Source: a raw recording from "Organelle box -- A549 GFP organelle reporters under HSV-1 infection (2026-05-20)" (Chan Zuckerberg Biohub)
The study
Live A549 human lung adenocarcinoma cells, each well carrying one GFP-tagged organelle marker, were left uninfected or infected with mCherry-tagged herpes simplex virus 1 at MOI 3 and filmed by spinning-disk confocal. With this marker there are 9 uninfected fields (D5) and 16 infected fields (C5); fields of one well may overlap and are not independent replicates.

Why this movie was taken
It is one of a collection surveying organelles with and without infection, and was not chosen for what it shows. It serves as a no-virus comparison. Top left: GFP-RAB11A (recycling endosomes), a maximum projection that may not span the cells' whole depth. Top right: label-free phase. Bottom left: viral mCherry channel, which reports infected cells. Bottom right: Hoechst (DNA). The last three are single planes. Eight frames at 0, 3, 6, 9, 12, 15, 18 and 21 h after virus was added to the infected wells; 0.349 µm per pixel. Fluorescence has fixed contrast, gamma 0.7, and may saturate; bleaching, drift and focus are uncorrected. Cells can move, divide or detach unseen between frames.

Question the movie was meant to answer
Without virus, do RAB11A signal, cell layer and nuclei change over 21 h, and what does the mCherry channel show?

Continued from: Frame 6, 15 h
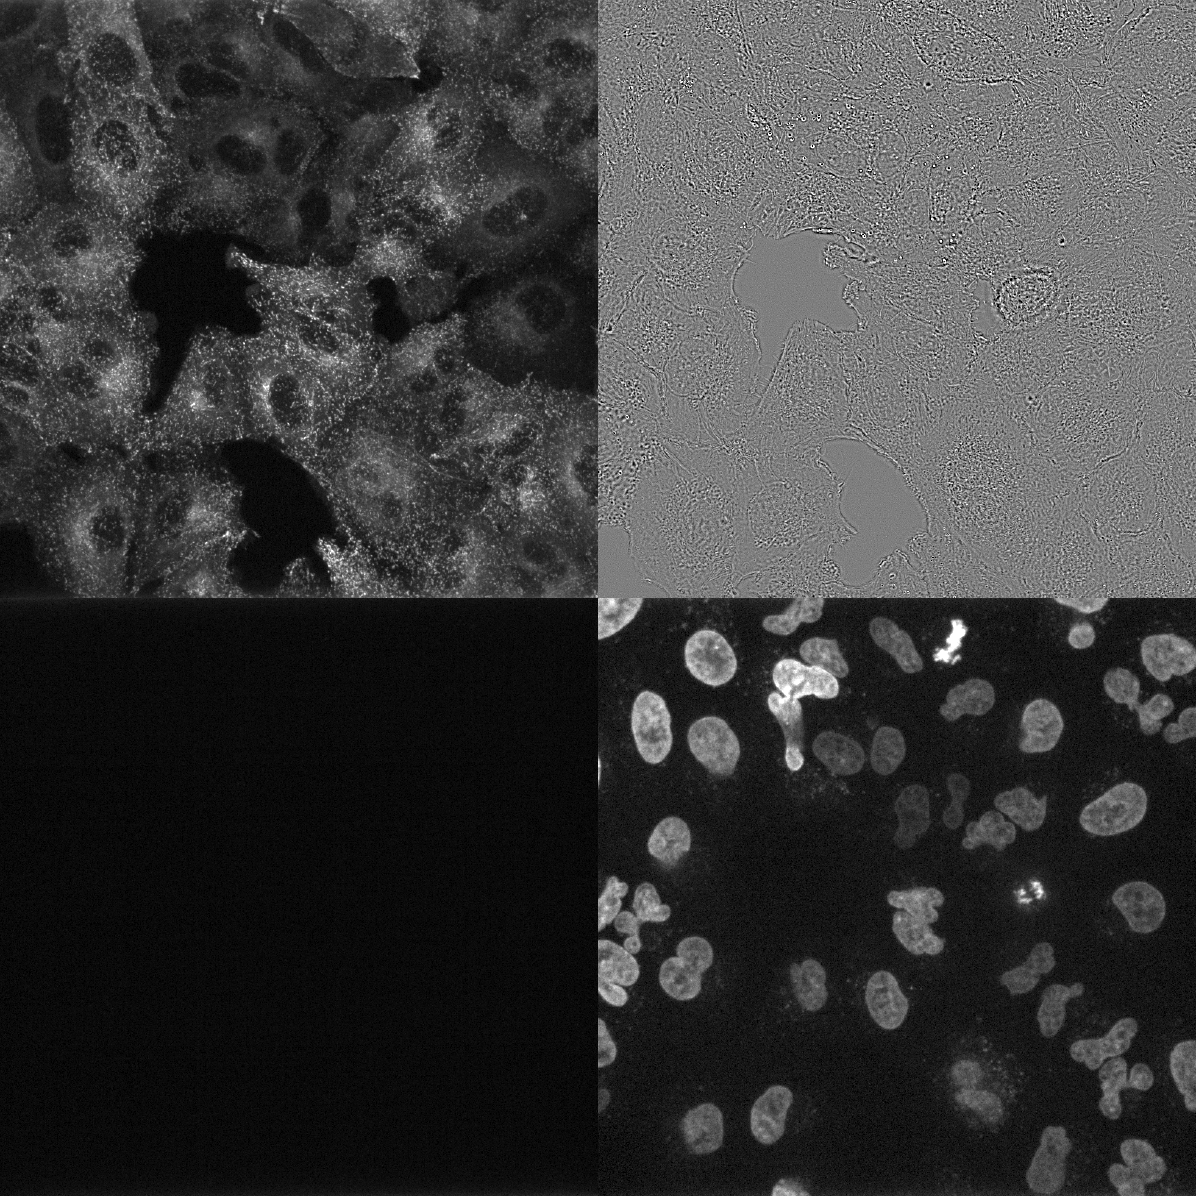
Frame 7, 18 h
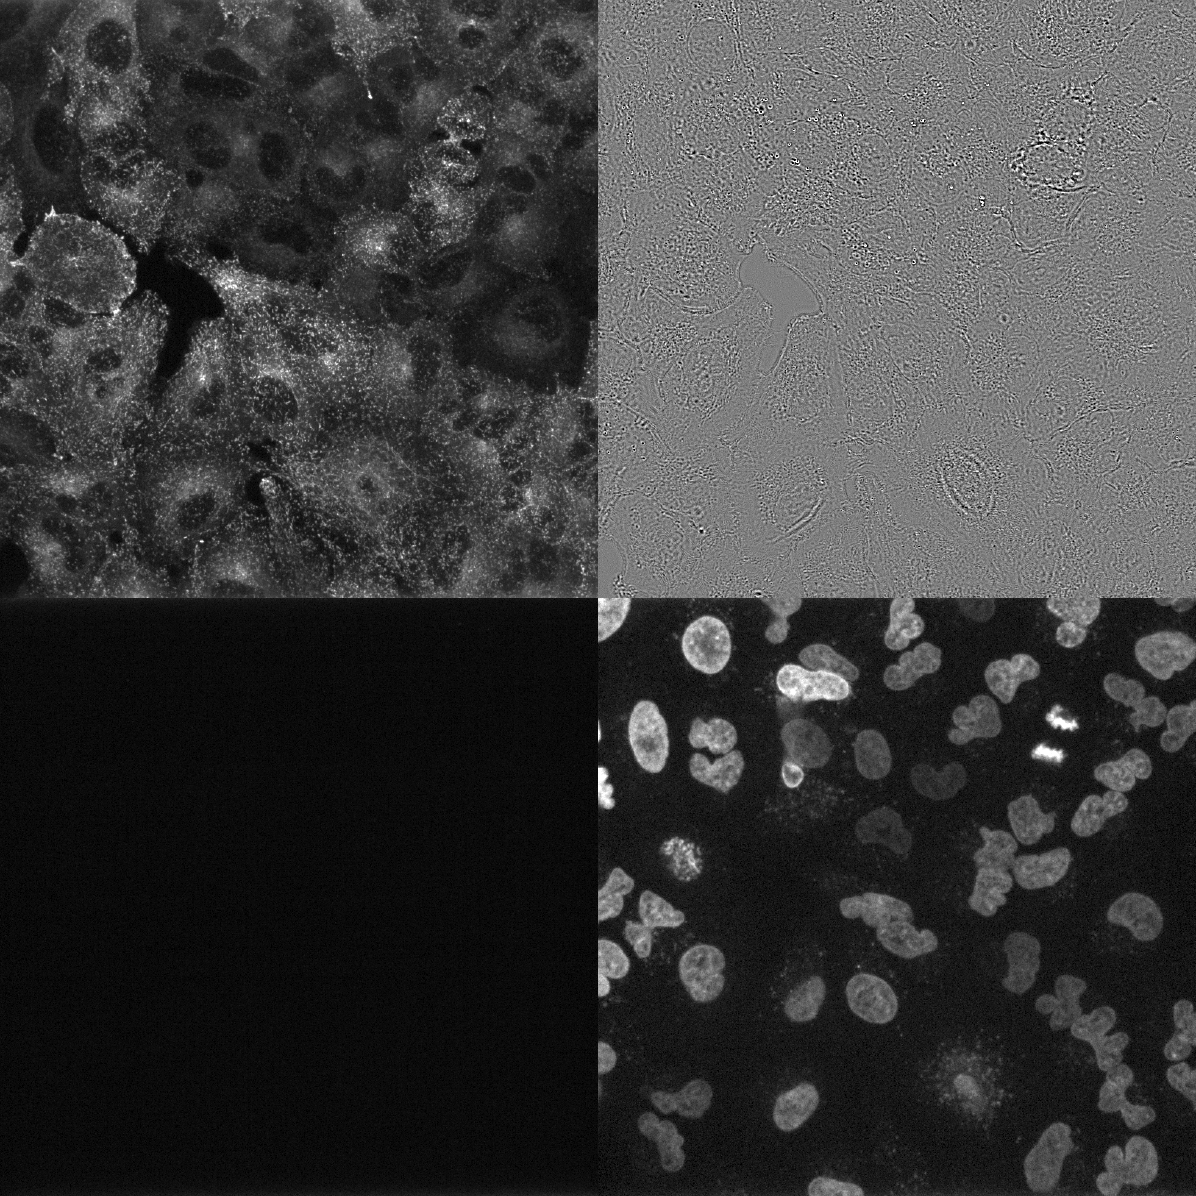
The uninfected sheet catches its first visible anaphase, already with a cleavage furrow. Toward its upper side, two compact Hoechst-bright plates lie parallel, about 12 µm apart. The cell is pinched between them, with RAB11A in a mass on each side and a bright concentration at the narrow waist. In other cells, RAB11 and its partner FIP3 bring recycling endosomes into the furrow and midbody [PMC3310825], so these endosomes may be supplying membrane for cytokinesis. No chromatin bridge or lagging chromosome shows in this plane, so some lobing may arise later, during nuclear envelope reassembly, though small segregation errors would be missed.

Beside the main gap, another cell has rounded up, with thread-like chromatin suggesting late prophase or prometaphase. RAB11A is spread through it without a juxtanuclear cluster, and peripheral spikes probably mark retraction fibres. Ragged, very bright chromatin at the sheet's outer edge is probably a third mitosis, cut off by the field. Several single nuclei have become close, lobed pairs, probably daughters. The upper metaphase-like plate is gone, with two lobed nuclei nearby; the clumped cell farther in has re-spread, favouring mitosis over early death.

The lower very bright nucleus is now only haze and a small ring-like body, and an ordinary dim nucleus lies beside it. The haze suggests displacement out of plane more than breakup. Spreading has nearly closed the lower gap and shrunk the main one. mCherry stays dark.

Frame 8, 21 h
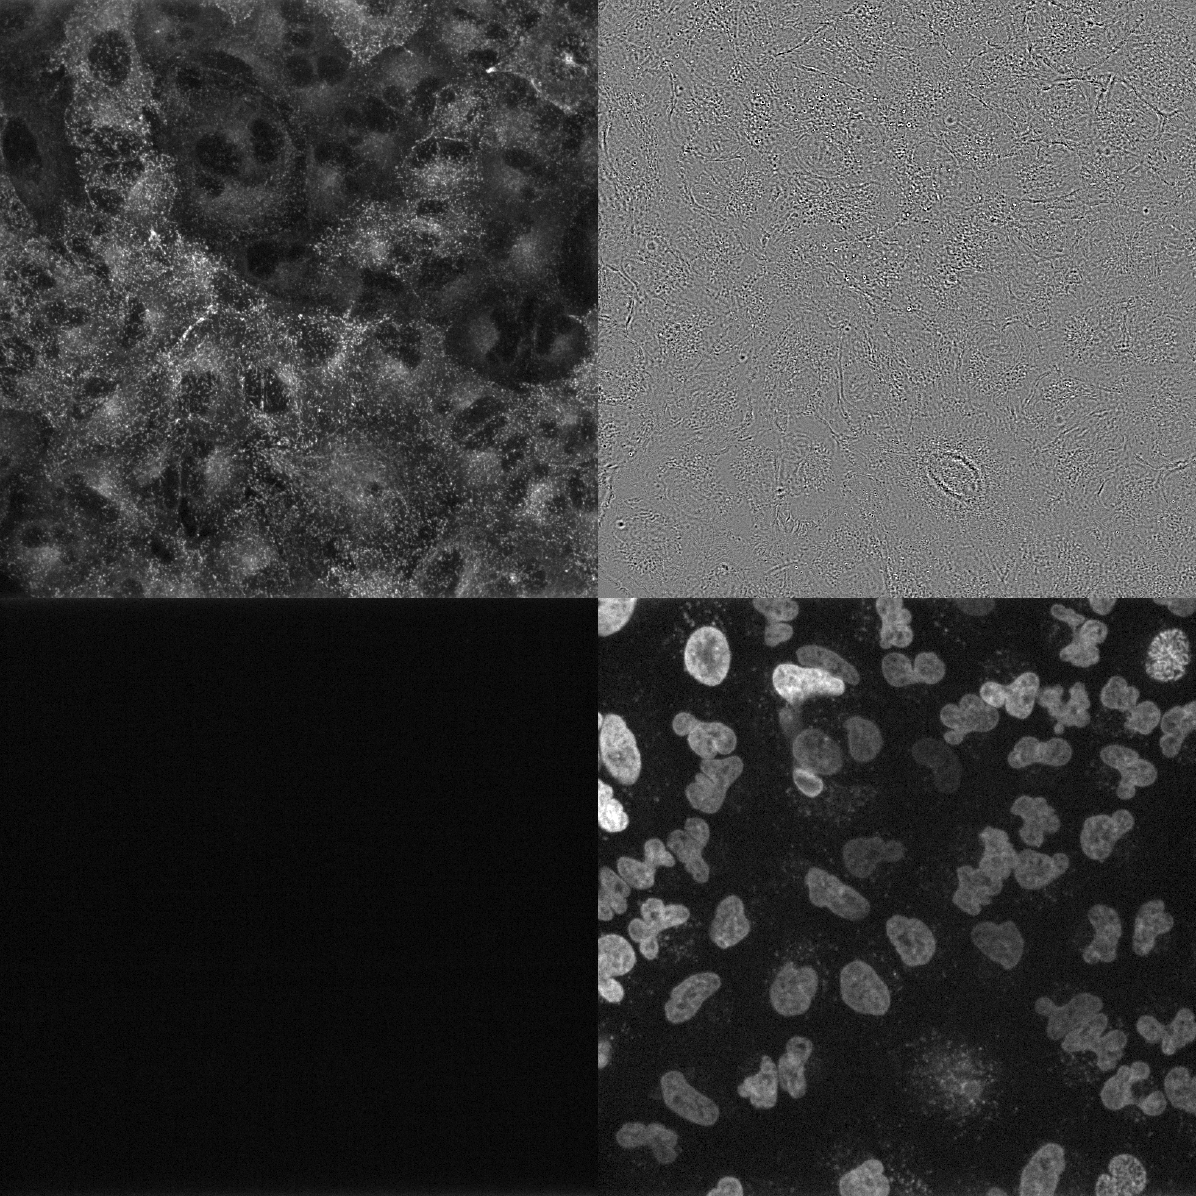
The uninfected layer has become nearly confluent: spreading cells have closed the main gap, and the RAB11A-labelled margins now meet across it.

The anaphase cell has finished dividing. In place of its two compact plates lie one strongly lobed nucleus, with a small body beside it, and one bilobed nucleus, so an apparently clean anaphase was followed by misshapen nuclei. This fits uneven envelope reassembly, perhaps around chromosomes missegregated outside this plane. The rounded cell by the gap has re-spread, and two lobed nuclei near its position are probably its daughters. RAB11A is punctate there again. Toward the upper edge, another nucleus has granular, condensed chromatin beneath a bright RAB11A focus, probably prophase, with endosomes still clustered. A second, lobed nucleus at the layer's lower edge has similarly granular chromatin and a RAB11A focus between its lobes, so a misshapen nucleus may again be entering mitosis. Ordinary oval nuclei also persist.

The ring-like body remains intact and looks larger, again fitting a nucleus mostly out of plane. Over 21 h, RAB11A changed mainly with cell shape and mitosis, while mCherry stayed dark; migration, division and nuclear lobing therefore need no virus.

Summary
A549 cells form a migrating, dividing epithelial-like sheet, in which RAB11A helps return endocytosed membrane to the surface. At 0 h the sheet surrounded a large gap, and GFP-RAB11A marked scattered puncta plus juxtanuclear clusters, consistent with recycling endosomes gathered near centrosomes.

Cells spread into the gaps, probably by actin-driven protrusion. Cell-free area fell from about 24% at 0 h to 19% at 3 and 6 h, then to almost none by 21 h. One cell probably rounded for mitosis at 3 h and was binucleate from 6 h, with both nuclei sharing one RAB11A focus. A bridge cell contracted around a metaphase-like plate at 6 h, losing its RAB11A cluster. By 9 h its two flattened daughters had RAB11A gathered near their nuclei again.

Mitoses became frequent from 12 to 15 h, and an anaphase cell with a cleavage furrow at 18 h had RAB11A at its waist. Many later divisions were followed by strongly lobed nuclei, widespread by 21 h. No death was confirmed: suspected cases at 3 and 15 h were better explained by mitosis, and one very bright nucleus's partial loss from view probably reflects focus, though breakup is not excluded.

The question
The movie answers this partly. The layer and nuclei clearly change: 0, 12 and 21 h show gap closure, 6 and 18 h show mitosis, and 15 and 21 h show increasing lobing. RAB11A layout follows the cell cycle and cell shape, losing its cluster at 6 h while interphase cells stay punctate throughout. Mean RAB11A signal per cell-covered area stays within about 10% of its 0 h value, so no large change shows; bleaching, focus, thickness and saturation could hide a smaller one. The mCherry panel stays at background in every frame, whereas in one infected field its mean rises about sixfold by 21 h. This does not exclude very weak signal. One field cannot represent all uninfected cells, or separate culture effects from imaging effects.

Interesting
1. Early and late divisions seem to differ. The 6 h mitosis gave fairly regular nuclei, whereas many nuclei after 15 h, including the anaphase cell's products, were lobed. Other uninfected fields contain lobed nuclei already at 0 h and do not all show the same late rise. Accumulated Hoechst and light damage, crowding or A549 instability could act; light with a related Hoechst-based dye impairs segregation in other cells [PMC10509460]. The increase here is clear, its cause unknown. Test: vary dye and light dose, and film lamin and histone markers every few minutes.

2. RAB11A may follow a mitotic cycle: a tight focus before division and in prophase-like cells (12 and 21 h), dispersal in prometaphase and metaphase (18 and 6 h), and concentration at the furrow (18 h). Moderately sure, from few cells. Test: fast volumetric imaging with centrosome and tubulin markers.

3. One cell by the lower gap kept scattered cytoplasmic Hoechst dots throughout, without visible division, while its nuclear lobes left the plane, returned at 15 h and nearly left again. Cells in other uninfected fields have similar dots. They could be mitochondrial DNA, dye in lysosomes or mycoplasma. The dots are clear, their identity is not. Test: mitochondrial and lysosomal co-labelling, mycoplasma PCR and Hoechst z-stacks.

